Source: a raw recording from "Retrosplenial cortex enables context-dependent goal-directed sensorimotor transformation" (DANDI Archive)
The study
Thirsty head-fixed mice learn to lick for water within 1 s of a brief whisker deflection, but only while one of two alternating background noises plays; licking after a tone is always rewarded. The authors ask how context changes the flow of cortical activity from sensation to movement.

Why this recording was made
It is one of many, and a calcium-insensitive control for the calcium-imaging mice. Awake mouse PB193, left dorsal cortex imaged through the cleared skull by widefield fluorescence; single cells are not resolved. The marker is GFP (line inferred), so changes reflect blood, movement or stray light, not calcium. One grey panel shows dF/F minus each pixel's 25th percentile, from -2.4% (black) to +9.6% (white), without haemodynamic, motion or bleaching correction. Anterior is right, lateral up, midline along the bottom; the top right corner is outside the brain. Pixels are 27.8 µm. The 200 frames cover 0 to 29.85 s, 0.15 s apart, each averaging 15 raw frames, so faster changes are blurred. Background is pink noise (whisker rewarded). Whisker deflection (3 ms) at 2.9 s, first lick about 3.5 s, then water; other movements are not listed. The clip was not chosen for its content and may be uneventful.

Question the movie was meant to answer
Without a calcium indicator, does brightness change around the whisker deflection, licking or at other times, and if so where?

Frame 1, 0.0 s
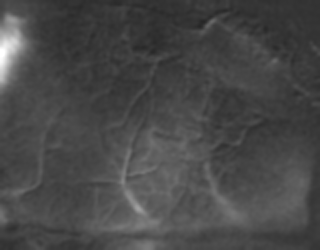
The dorsal cortex of an awake, thirsty mouse is seen here through GFP, whose fluorescence does not follow calcium, so spikes cannot light it directly. What can change the signal is mostly blood: haemoglobin absorbs both the excitation light and GFP's emission, so tissue dims as vessels fill and brightens as they empty or narrow. Active neurons and arousal are known to dilate arterioles over about a second or more, and brain movement can shift vessel edges within one frame. The whisker deflection at 2.9 s, in the rewarded noise context, and the licking that follows will test how much of a calcium-like response these processes can mimic.

Before any stimulus, the cortex is already off its baseline. Most parenchyma sits slightly above its 25th percentile, with the medial and frontal cortex a little higher, and long surface vessels running toward the midline, probably veins draining to the sagittal sinus, stand out brighter still. This fits lower blood volume there than at baseline, though slight displacement could contribute, as the paired bright and dark edges along the anterolateral border suggest. The intense posterolateral patch at the field's edge is probably stray light or movement, being too strong and too confined for ordinary haemodynamics.

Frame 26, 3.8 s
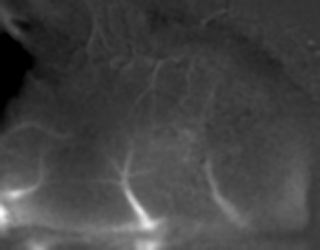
The mouse has just begun licking, but the cortical signal started to change before the first lick was registered. The cortex settled toward baseline by 2.5 s as the veins faded. Around the deflection, from 2.9 to 3.2 s, it brightens by about 0.6%, most in central cortex and its branching vessels rather than whisker cortex. The branches were already brightening before the deflection, and a rise of about 0.9% had followed 0.6 s without a listed stimulus, so this is no clear sensory response. A related task also gave no clear whisker response in calcium-insensitive mice, only positive midline and frontal signals (PMC8285666).

At 3.3 s, about 0.2 s before the first lick, sharp relief along the anterolateral border shows that the brain shifted, and the midline veins and probable sagittal sinus jump by 1 to 2%. The veins reach about 4% by 3.8 s, while posterolateral cortex and the border darken. Preparation for licking, or a body movement, probably shifted the brain and squeezed or drained these veins; slow arteriolar dilation would not explain such abrupt, opposite changes. When mice start to run, their midline draining veins likewise lose haemoglobin first (PMC11931294). The posterolateral edge patch flips from bright to below the display range; having also vanished at 0.6 s, it better fits movement or stray light than blood.

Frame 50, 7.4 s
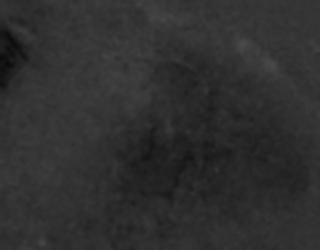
The cortex now shows what looks like functional hyperaemia: arterioles dilate, and the extra haemoglobin dims GFP. First the veins and probable sagittal sinus brighten further, peaking at 4.5 s at 7 to 8% with much of the tissue above 2%. A second vessel tree, separate from the bright veins and probably arterial, then starts to darken at 4.7 to 4.8 s, and by 5.1 s the dip is deepest close to the atlas position of tongue and jaw sensory cortex. It spreads into central and frontal cortex, and at 5.9 s nearly 60% of the cortex in view is more than 1% below baseline, with a lateral patch below the display range. It recedes through 6.8 s and is almost gone at 7.4 s. An onset nearly 2 s after the deflection and just over 1 s after the first lick suits neurovascular coupling, and the site suits orofacial cortex engaged by licking, though whisker input and arousal cannot be separated.

The veins lose most of their brightness abruptly, between 4.8 and 5.1 s, and the remainder by about 6.8 s. They had stayed bright for well over a second, which fits less venous blood better than mere displacement; their fall as the arterial tree fills suggests that the veins refill too. Without calcium sensing, the cortex thus produces a brightening, then a dip.

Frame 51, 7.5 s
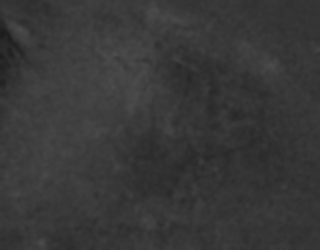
The arterioles go on relaxing, and the whole cortex gains brightness in one step as the blood-volume dip ends. Between 7.4 and 7.5 s most of the imaged cortex rises by about 0.5%, most where the central dip was, so that only a faint, diffuse dimming remains there. The dark vessel segments have been losing contrast steadily for about 0.7 s, and what is lost now continues that fade, as expected of arterioles returning to resting diameter.

The wide step is faster than the local fade, so a drop in venous blood, or residual pulse or breathing that frame averaging does not remove, probably adds to it. The fine vessel pattern gains no paired bright and dark edges, so brain displacement is not needed to explain the change, although the dark posterolateral edge patch shrinks in the same step. One frame cannot show whether the wider gain lasts.

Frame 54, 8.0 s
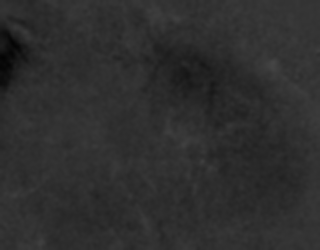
Blood is probably refilling lateral and anterior cortex, so haemoglobin dims GFP there a second time. The dimming builds over successive frames from 7.7 s. By 8.0 s it is deepest in lateral cortex, probably the patch that darkened around 5.6 s, with a short dark vessel segment beside it and a weaker arc into frontal cortex. Posterior cortex loses the slight brightness it had at 7.5 s, so that brightening was transient, while the medial-central dip no longer stands out. The area outside the brain hardly changes, which argues against a drop in illumination.

The posterolateral edge patch instead darkens abruptly between 7.7 and 7.8 s, suggesting a new movement. Dilation triggered by that movement should lag it, but this dimming begins earlier, so earlier licking, arousal or spontaneous vasomotion are likelier drivers. Displacement could sharpen vessel edges, but it explains the broad, graded dimming less well. Recurrence about 5 s after the whisker deflection makes this site look prone to blood-volume swings rather than specifically whisker-driven.

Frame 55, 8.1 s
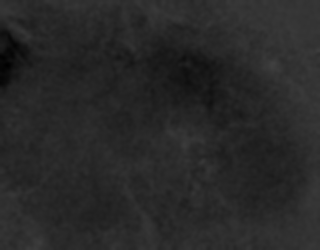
The cortical dimming is no longer confined to lateral and frontal areas: within 0.15 s posterior and medial cortex also fall, by roughly half a percent, while the lateral patch stays the darkest site and looks broader. Extra haemoglobin remains the likeliest cause of the graded lateral dip, which has been building since 7.7 s. The near-simultaneous posterior fall is fast for arteriolar dilation alone, though. Venous filling, or residual pulse or breathing, probably adds to it, and one frame cannot show whether it lasts.

The fall is smooth: vessels gain no paired bright and dark edges, unlike at 3.3 s, so a sideways shift is unlikely, although a slight focus change could still dim the cortex evenly. The area outside the brain barely dims, which argues against a lamp drop. No whisker deflection or lick is listed here, so an indicator-free cortex can evidently dim widely within one frame.

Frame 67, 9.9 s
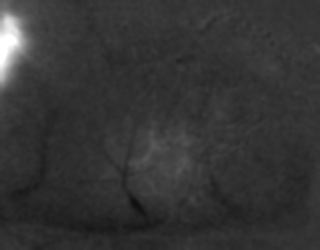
Blood is probably leaving a small region of central cortex even as the wider refilling ends. GFP there rises from about 8.4 s along fine branching vessels and the tissue between them, is strong by 9.0 s and persists at 9.9 s. This local, sustained rise suggests narrowed arterioles, perhaps an undershoot after the earlier dilation or spontaneous vasomotion; without calcium sensing it could still pass for activation. The lateral dip recedes over the same second. The wider dimming seen at 8.1 s was not a one-frame flicker: it deepens slightly at 8.3 s and lasts in posterior cortex to about 8.9 s.

The midline veins change much faster. They are slightly dark at 9.0 s. Paired bright and dark vessel edges at 9.3 s show that the brain shifted, and by 9.5 s the veins and a band that is probably the sagittal sinus brighten by about 1%. The brightening is mostly gone one frame later, and by 9.9 s the same veins are sharply dark. Such swings fit a movement that changes venous pressure, rather than slow neurovascular drainage. The edge patch's flip to bright at 9.5 s supports movement, though none is listed.

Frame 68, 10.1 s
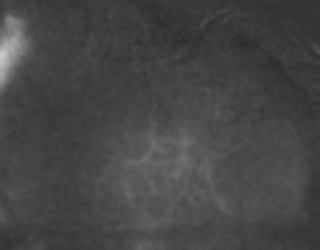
The mouse probably moved, or the pressure in its veins dropped abruptly, because the vein darkening of 9.9 s is gone one frame later. The midline veins rise by about 2% and lose their sharp dark outlines, the probable sagittal sinus rises by 1.5%, and a frontomedial vessel flips from dark to bright. Slow drainage after neural activity could not reverse this fast. In other work on mice, body movement shifts the brain and changes intracranial pressure (PMC11931294), but no body movement is listed here. The anterolateral border darkening and the posterolateral edge patch losing much of its brightness in the same step also favour movement.

The central vessel network keeps its position and stays bright, so a large sideways shift is unlikely, and a sustained local fall in blood volume remains the better reading there. Around it, medial and frontal cortex brightens by more than 1% and posterior cortex by a little less, one of the largest single-frame rises so far. That is too fast for arteriolar narrowing alone; venous emptying or a focus change probably contributes.

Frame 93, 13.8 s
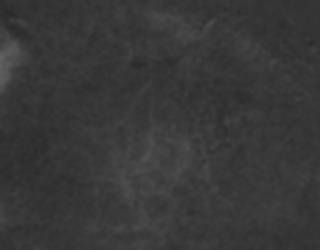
The veins draining medial cortex probably emptied briefly, or were pressed or displaced by a movement, late in an otherwise quiet interval. First the brightening of 10.1 s fades to near baseline by about 11 s, so the fall in central blood volume was temporary. The same vessel network then brightens again, and from 12.3 to 13.1 s it stands out from the tissue as clearly as before, as if its arterioles narrowed a second time; with no listed event, spontaneous vasomotion fits.

At 13.2 s the veins running to the midline, the tissue around them and the probable sagittal sinus are abruptly bright, by about 2 to 3%, while lateral cortex darkens. A vein segment that was dark at 12.6 s flips to bright. This resembles 3.8 s, but with no whisker deflection and no listed lick, so the pattern needs no sensory input; an unlisted lick or body movement is possible. It is gone by 13.5 s, much faster than the earlier fade, which favours a short mechanical or pressure change over neurovascular drainage. Paired bright and dark vessel edges laterally suggest displacement too. The edge patch stays bright through 13.2 s and drops only afterwards, probably as the mouse moved again.

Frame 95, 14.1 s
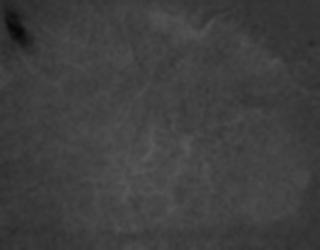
Blood is probably leaving much of the cortex, most evenly through small vessels, as the brain goes on brightening after the short darkening near 13.5 s. GFP climbs by a few tenths of a percent per frame: lateral and posterior cortex gain first, at 14.0 s, when the midline veins dim slightly, and by 14.1 s medial and frontal cortex have joined, for a total of roughly half a percent in 0.3 s.

Because the rise continues over several frames, arterioles narrowing back after that darkening could contribute, with venous pressure or residual pulse and breathing adding to it. The fine central vessels keep their positions and gain no paired edges, so the tissue has not visibly shifted, even though the posterolateral edge patch loses its brightness and a dark spot opens beside it. The area outside the brain and the midline strip change little, so a brighter lamp is unlikely. Unlike at 13.2 s, the midline veins do not stand out. With no listed stimulus or lick, indicator-free cortex can also brighten widely, the reverse of 8.1 s.

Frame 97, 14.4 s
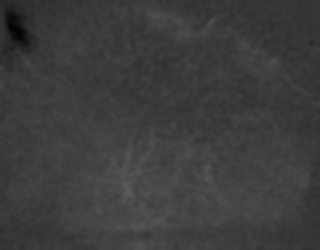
Blood is probably refilling lateral and central cortex while a branching vessel nearer the midline, likely a vein, empties slightly. The wide brightening of 14.1 s is therefore short-lived laterally: GFP there falls by a few tenths of a percent over two successive frames, and a thin bright vessel in central cortex fades with it. Medial cortex keeps most of its brightness, and the branches converging toward the midline, faint at 14.3 s, are distinct by 14.4 s.

This medial-bright, lateral-dark split is a much weaker version of 3.8 and 13.2 s, without their paired vessel edges and without a brighter sagittal sinus. A return within 0.3 s suits a change in venous pressure better than arteriolar dilation, though slower dilation could be starting laterally. The posterolateral edge patch stays dark, so the cortical reversal does not simply track whatever darkened it. No stimulus or lick is listed here.

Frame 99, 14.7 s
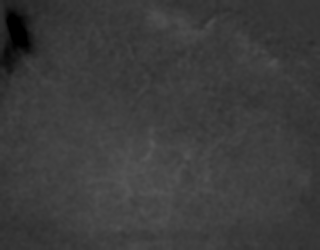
The vein-like branches near the midline probably refilled, since their brightening lasts only a few tenths of a second. Distinct at 14.4 s, they are mostly lost by 14.6 s and faint at 14.7 s, a change of only about 0.2%, while the tissue around them keeps much of its diffuse brightness. A short curved vessel just anterior to them remains, so the loss is not a blur across the whole field. Without paired edges on neighbouring vessels, a small venous pressure swing, perhaps with residual pulse or breathing, fits better than displacement, and it is too quick for drainage after neural activity.

Lateral cortex does not clearly dim further, which gives no support to my suggestion that slower arteriolar dilation was starting there. The posterolateral edge patch meanwhile deepens and gains a second dark lobe over both frames, so movement or stray light is probably still changing there. The medial veins fade as it grows, but nothing shows that one causes the other.

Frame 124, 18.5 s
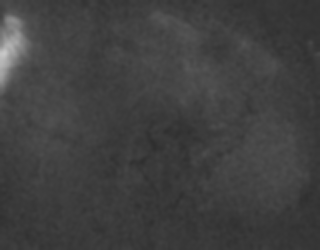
The mouse probably made repeated movements that shifted its brain and disturbed its venous blood. At 15.3 s vessels across the cortex, the anterolateral border and the probable sagittal sinus carry paired bright and dark edges, a clear sign of sideways displacement, and the cortex brightens. Within 0.15 s the veins running to the midline and the sinus brighten too, peaking near 2.6% at 15.8 s, so venous emptying or compression follows the shift almost at once. The veins fade by 16.5 s. Milder relief at 17.0 to 17.1 s precedes a second brightening of similar strength at 17.3 s, and a third, briefer one comes at 18.0 s. Their bright trunks mostly lack dark partners, so less venous blood fits better than displacement alone. The edge patch is dark at 15.9 s but bright at 17.3 s, so it does not predict venous state.

The veins lose their brightness by 18.2 s, and the fine branches of central cortex then turn dark, including the curved vessel bright at 14.7 s. This resembles the sequence after 3.3 s, suggesting delayed arteriolar dilation, perhaps with arousal. No such dip followed the movement at 15.3 s within 2 s, so the link is loose, and no stimulus or lick is listed.

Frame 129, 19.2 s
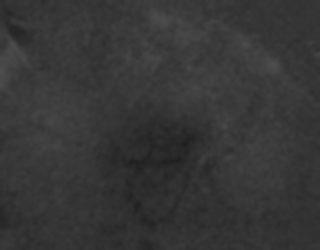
Arterioles in central cortex are probably dilating, and the extra haemoglobin dims GFP there, which strengthens the delayed dilation suggested at 18.5 s. The dip grows steadily over about half a second: fine branches darken and look thicker by 18.9 to 19.1 s, and the tissue between them darkens too, as expected if smaller vessels also fill. This graded, confined build-up, less than 2 s after the venous brightening at 17.3 s, suits neurovascular coupling or arousal after movement, with no listed stimulus or lick. Unlike at 5.6 s, lateral cortex shows no comparable dip, so the two sequences match in timing more than in site.

The last step is different. At 19.2 s the upright branch, on the lateral side of the dip, loses its darkness, while a transverse segment and branches nearer the midline stand out. No paired edges appear, so the brain need not have shifted. The lateral, probably upstream, part of the tree may be starting to narrow while the rest is still dilated, and the midline veins darken slightly. The posterolateral edge patch collapses from bright to partly dark, but nothing in the cortex tracks it. The diffuse central dip survives.

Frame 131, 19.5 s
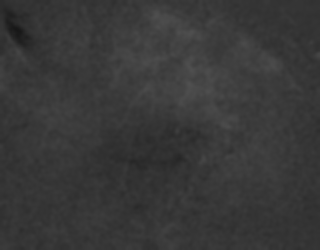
The extra blood in central cortex is probably starting to drain while lateral cortex, just beside it, loses blood. The central GFP dip stays in place but becomes shallower at 19.4 s, by about 0.4%, and holds at 19.5 s, when its transverse dark vessel is softer but still present. Its survival through another change at the posterolateral edge patch, which loses its bright part and deepens, further supports a blood-volume origin.

Lateral cortex brightens by about 0.3% in the same step and keeps it, and by 19.5 s thin bright branches stand out there, as if those vessels held less blood. Since lateral and central cortex rise together with no paired edges, the simplest reading is that arterioles begin narrowing across both, with a venous pressure change perhaps adding to it.

The dark branches nearer the midline, which had just emerged at 19.2 s, mostly fade by 19.4 s and are nearly gone by 19.5 s. This is quick for arteriolar relaxation and favours a brief change in venous pressure there. No stimulus or lick is listed.

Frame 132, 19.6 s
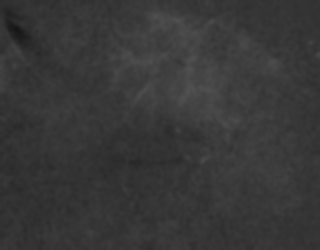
Little changes in this one frame, so the cortex is probably still in the blood redistribution that began at 19.4 s. Posterior cortex dims by about 0.2%, continuing a decline already under way in the previous frame and no larger than the usual difference between frames, while the cortex as a whole stays level. A slight gain of blood or a pulse or breathing residue would be enough to explain it.

Lateral cortex keeps its brightness, and a thin oblique branch there stays bright and looks sharper, so the loss of blood from those vessels has not been cut short. The central transverse vessel is thinner and fainter, and the dip around it no deeper, in keeping with slow drainage. No paired edges appear, so the brain has not visibly shifted. No stimulus or lick is listed, and this interval shows how small the quiet-state changes are beside those around licking.

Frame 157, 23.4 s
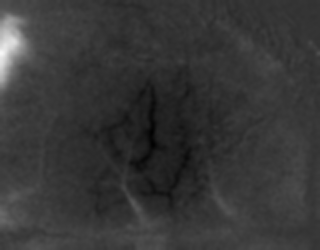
Arterioles in central and lateral cortex probably narrow, then dilate strongly, giving the broadest blood-volume dip since the one after licking. Brightness spreads from lateral cortex down a branching tree into central cortex, where the dip has gone by 20.0 s and the tree is brightest near 20.6 s, as if holding less blood. The lateral blood loss at 19.5 s was therefore an early part of a wider narrowing.

At 21.0 s sharp relief returns along the anterolateral border, so the mouse probably moved, and by 21.2 s the midline veins brighten to about 4% and the probable sagittal sinus to nearly 3%. They ebb, then brighten again more weakly by 21.8 s, and the cortex brightens widely by 22.1 s. Lateral cortex darkens from 22.2 s, the tree turns dark by 22.5 s, and from 22.8 to 23.1 s about 40% of the cortex in view is more than 1% below baseline, against nearly 60% at 5.9 s. By 23.4 s the tissue recovers, mostly laterally, while the tree stays dark. Bright veins beside dark arterioles argue against a lamp or focus change.

This repeats the sequence after 3.3 s: displacement and venous brightening, then a dip just over 1 s later. With no listed stimulus or lick, movement and arousal are likely drivers.

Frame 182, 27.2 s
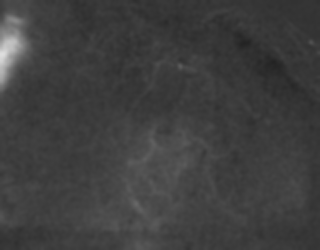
Arterioles in central cortex relax back from their dilation and then probably narrow past baseline, so GFP there swings from dim to bright. The dark tree thins steadily at 24.0 and 24.6 s and is lost by 25.2 s, leaving only diffuse dimming. By 26.0 s the same branches are bright, and they stay so at 27.2 s. This slow reversal along a fixed tree suits an undershoot or spontaneous vasomotion, as after 8.4 s.

The midline veins are dark at 26.0 to 26.4 s while the tree is bright, as at 9.9 s. Delayed drainage of the extra blood is possible, but a venous pressure change could also do this.

At 26.6 s paired bright and dark vessel edges show that the brain shifted, probably with a movement. The veins flip from dark to bright with it, reaching nearly 3% at 26.9 s together with the probable sagittal sinus, and lose half of this in the next frame. Lateral cortex and the anterolateral border darken meanwhile. So displacement is again followed at once by venous brightening. No new arterial dip has appeared by 27.2 s. The posterolateral edge patch stays bright throughout, so it marks movement less reliably than I assumed.

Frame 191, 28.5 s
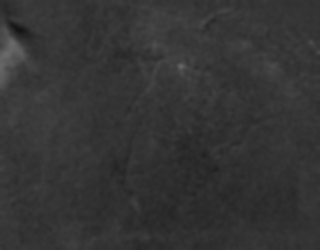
Blood probably refills central cortex, ending the narrowing seen there since 26.0 s and leaving at most a very weak dip. The bright arterial tree fades from 27.5 s and is lost by 27.9 s. The surrounding tissue then dims gradually, and by 28.5 s it is slightly darker than lateral and posterior cortex. This comes 1 to 2 s after the displacement and venous brightening at 26.6 to 26.9 s, but the tree only returns to neutral and never turns dark, so this movement was not followed by clear arteriolar dilation. Spontaneous vasomotion ending explains it as well.

Posterior cortex brightens diffusely to about 1.2% at 27.8 s, then dims over the rest of the interval, so cortical regions do not change together. At 27.6 s, the veins running to the midline turn dark, having been bright at 27.2 s, and by 27.9 s they have largely faded. So brief a change favours venous pressure or displacement over drainage.

The anterolateral border loses its darkness in one frame, and by 28.5 s a lateral vessel has faint paired edges, so small movements probably continue.

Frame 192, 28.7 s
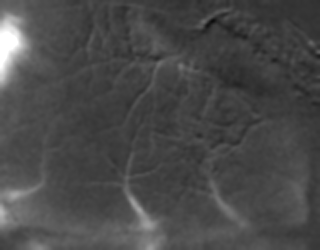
The mouse probably made an abrupt movement that shifted its brain and, within the same 0.15 s, emptied or compressed its superficial veins. The veins running to the midline brighten along much of their length, by 2 to 3% where they approach the probable sagittal sinus, which itself brightens by about 2%, unevenly. Posterior and medial cortex also gain 0.5 to 1%. The main trunks lack matching dark partners, so less venous blood fits better than a sideways shift alone. Displacement is real too: sharp relief returns along the anterolateral border, and a central vessel gains a dark edge beside a bright one.

Frontolateral cortex hardly changes in this step and looks dark mainly because its neighbours brighten, so no arteriolar dilation is visible there. This is the pattern of 3.3, 21.0 and 26.6 s, the latter two without a listed stimulus or lick. Displacement and venous change starting within one frame argue for a mechanical or pressure cause over neurovascular drainage. The same order is known from running mice, whose large draining veins lose haemoglobin before cortical vessels gain it (PMC11931294). The edge patch brightens sharply, whereas it went dark at 3.8 s, so its sign is not informative.

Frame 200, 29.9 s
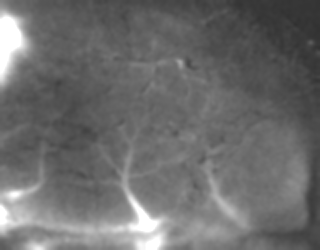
The superficial veins probably stay emptied or compressed after the brain slides back, separating a blood change from displacement. By 28.8 s the veins running to the midline reach about 6%, and the probable sagittal sinus climbs to the same level by 29.6 s. Both persist at 29.9 s, whereas the relief along the anterolateral border weakens by 29.7 s and is nearly gone by 29.9 s. Frontolateral cortex dims slightly at 29.0 to 29.1 s and recovers with that relief, so this was probably positional rather than arteriolar dilation.

Lateral and frontal cortex brighten from 29.4 to 29.9 s while the area outside the brain stays dark, so lower blood volume or a focus change fits better than a brighter lamp. The central arterial tree meanwhile turns faintly darker than the tissue around it, about 1 s after the movement. That could be the start of dilation, but the recording ends before any dip could be confirmed.

Without calcium sensing, and with no listed whisker deflection or lick, this cortex thus brightens most strongly at the midline veins and sinus. The veins come close to their 7 to 8% peak at 4.5 s, after licking began, and more of the tissue exceeds 2% than at that time.

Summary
GFP in this dorsal cortex does not report calcium. Its brightness mainly follows light absorption by haemoglobin, with brain displacement added, so tissue brightens as vessels lose blood and dims as they fill. Probable veins drain toward the midline sinus, and a separate, probably arterial tree supplies central and lateral cortex.

The veins are already bright at 0.0 s and fade by 2.5 s. Around the whisker deflection the cortex brightens by only about 0.6%, mostly outside whisker cortex. At 3.3 s, just before the first lick, the brain shifts and the veins start to brighten, peaking with the sinus at 4.5 s (7 to 8%). Lateral and then central cortex dims from about 4.7 s, most widely at 5.9 s, probably as arterioles dilate. A weaker dimming spreads at 8.1 s. Central cortex then brightens (9.0 to 10.1 s, again 12.3 to 13.1 s). Later, unlisted movements probably cause the vein brightening at 9.5, 13.2, 15.8, 17.3, 21.2 and 26.9 s. Central dips follow at 19 s (small) and 22.8 s (large), the same tree turning bright near 20.6 and 26 s. From 28.7 s the veins and sinus brighten to about 6%, lasting to the end.

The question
Yes, brightness changes without a calcium indicator, but the movie only partly answers what drives it. No clear whisker response appears: the rise around the deflection is widespread and no larger than one after 0.6 s without a listed event. Around licking, midline veins and sinus brighten from 3.3 s, starting before the first lick, then lateral and central cortex dims (4.7 to 7.4 s); these are the strongest vein brightening and broadest dip of the clip. Similar but smaller sequences occur with no listed event, notably at 21.0 to 23.4 s, and the brightening at 28.7 to 29.9 s comes close in the veins and covers more tissue. One trial, with other movements unlisted, cannot separate whisker input, licking, arousal and movement, or exclude a small whisker response. Another recording of this mouse and one of a second GFP mouse show the same order: vein brightening before the listed lick, then a dip near tongue and jaw cortex.

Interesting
1. Vein brightening precedes dimming of arterial territory by just over 1 s (after 3.3, 17.1 and 21.0 s), but not after 9.5, 13.2, 15.8 or 26.9 s; the two large dips follow the two largest of these brightenings. Running is known to lower haemoglobin in midline draining veins before cortical vessels fill, perhaps making space for the extra blood (PMC11931294). Moderately sure of the order, unsure what decides whether a dip follows. Test: align many trials to body video, muscle recordings and pupil size, with haemoglobin-absorption reflectance imaging.

2. The veins stay bright to 29.9 s after displacement relief fades, so their blood content probably fell, perhaps through compression or a pressure change. Fairly sure it is not sideways shift alone; unsure of the cause, and a focus change remains possible. Test: measure vein diameter and brain position by two-photon imaging, with intracranial pressure.

3. The central tree alternates between bright (9.2, 12.9, 20.6, 26.4 s) and dark (5.7, 18.9, 23.1 s) in place, suggesting vasomotion or an undershoot after dilation. Moderately sure of vessel origin, unsure of rhythm. Test: record longer during stillness, confirm arteries by smooth-muscle labelling, and block vascular tone locally.

